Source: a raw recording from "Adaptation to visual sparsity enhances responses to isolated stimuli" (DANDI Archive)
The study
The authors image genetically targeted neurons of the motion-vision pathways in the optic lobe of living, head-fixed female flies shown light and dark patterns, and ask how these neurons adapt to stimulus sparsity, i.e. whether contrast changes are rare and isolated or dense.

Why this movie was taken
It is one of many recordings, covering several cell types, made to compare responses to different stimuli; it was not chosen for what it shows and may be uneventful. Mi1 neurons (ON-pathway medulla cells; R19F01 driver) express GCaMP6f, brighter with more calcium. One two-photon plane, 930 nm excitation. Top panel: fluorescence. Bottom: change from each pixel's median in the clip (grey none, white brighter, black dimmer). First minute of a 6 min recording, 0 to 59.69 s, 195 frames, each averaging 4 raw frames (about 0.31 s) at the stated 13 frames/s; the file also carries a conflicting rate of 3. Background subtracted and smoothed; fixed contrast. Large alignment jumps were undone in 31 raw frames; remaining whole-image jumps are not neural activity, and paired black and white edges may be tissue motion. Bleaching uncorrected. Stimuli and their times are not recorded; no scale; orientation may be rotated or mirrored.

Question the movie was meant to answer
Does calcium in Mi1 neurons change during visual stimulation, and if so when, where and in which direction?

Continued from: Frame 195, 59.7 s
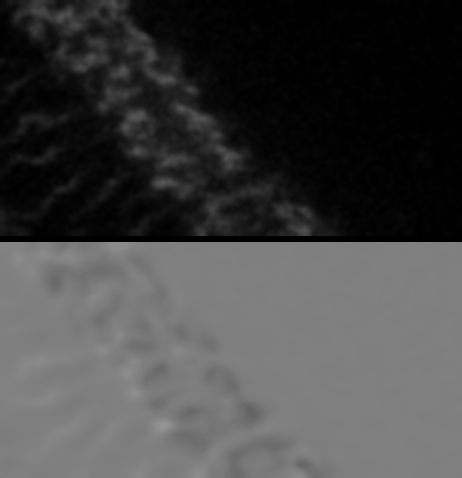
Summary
Mi1 neurons occur once per medulla column, so their array maps visual space. From other work, light hyperpolarises L1, relieving its glutamatergic inhibition; parallel routes, including GABAergic ones, also support Mi1's ON response [PMC6845231]. Mi1 then takes up calcium and probably excites T4. Calcium here starts high, peaks at 0.3 s and drains by about 2.5 s. Seven brief pulses then involve the whole strip, peaking about every 2 s from 4.3 to 16.9 s. A slower elevation follows, starting at the upper end at 18.2 s, reaching most of the ring-like group only at about 21 to 22 s, and subsiding by about 26 s. Four larger events come next. Columns fire mainly downward at 26.5 to 27.4 s, upward at 38.5 to 39.7 s and 45.2 to 46.8 s, and downward at 55.4 to 56.9 s. Inner and outer arbors rise nearly together, then calcium clears, usually followed by modest recovery. Shared pulses fit full-field flashes and ordered waves fit passing bright edges.

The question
Largely yes for whether, when and where; only partly for the link to light. Mi1 calcium clearly changes, mainly as brief increases followed by decay. The seven pulses span the strip, and the waves cross it in order, most cleanly upward at 45.5, 46.2 and 46.8 s and downward at 56.0, 56.3 and 56.6 s. After correcting for tissue jumps, local gains reach about four to five times the median, a lower limit because the brightest spots saturate the display. Photon speckle in the tissue-free area about doubles during each pulse but not at the 27.1 to 27.4 s peak, when fluorescence is higher. It is therefore probably stray stimulus light rather than scattered fluorescence, which ties the pulses to light coming on. Two other Mi1 flies recorded from the start also peak at 0.3 s, fall, and rise again near 4 s, as expected from a common protocol. For the waves the link to a stimulus remains inferred. Falls below the median, as at 48.6 s, do not prove suppression, because frequent activity raises the median. The movie cannot show whether sparse and dense contrast differ in effect.

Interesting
1. Mi1 pulses about every 2 s in step with probable stray light, then stops after 16.9 s. A periodic full-field flash is very likely and an intrinsic rhythm unlikely. The period depends on the stated frame rate: at the conflicting rate of 3 it would be about 9 s. Stimulus records, and imaging in darkness, would test this.

2. The same columns fire in either order, with inner and outer arbors rising together. This fits a moving edge and whole-cell depolarisation rather than a fixed delay gradient. I am confident of the reversal, which survives motion correction, but less so that paired arbors belong to one cell. Edges at several known directions, with sparse single-cell labelling and faster imaging, would test both.

3. When the flashes stop, calcium rises slowly from the upper end to the ring over about 3 to 4 s and stays up for several seconds, without a matching surge of speckle. It could be a response to a static or slowly changing pattern, or recovery from adaptation to the flashes; confidence in either is low. Repeating the flashes followed by uniform grey, or by darkness, would separate them.

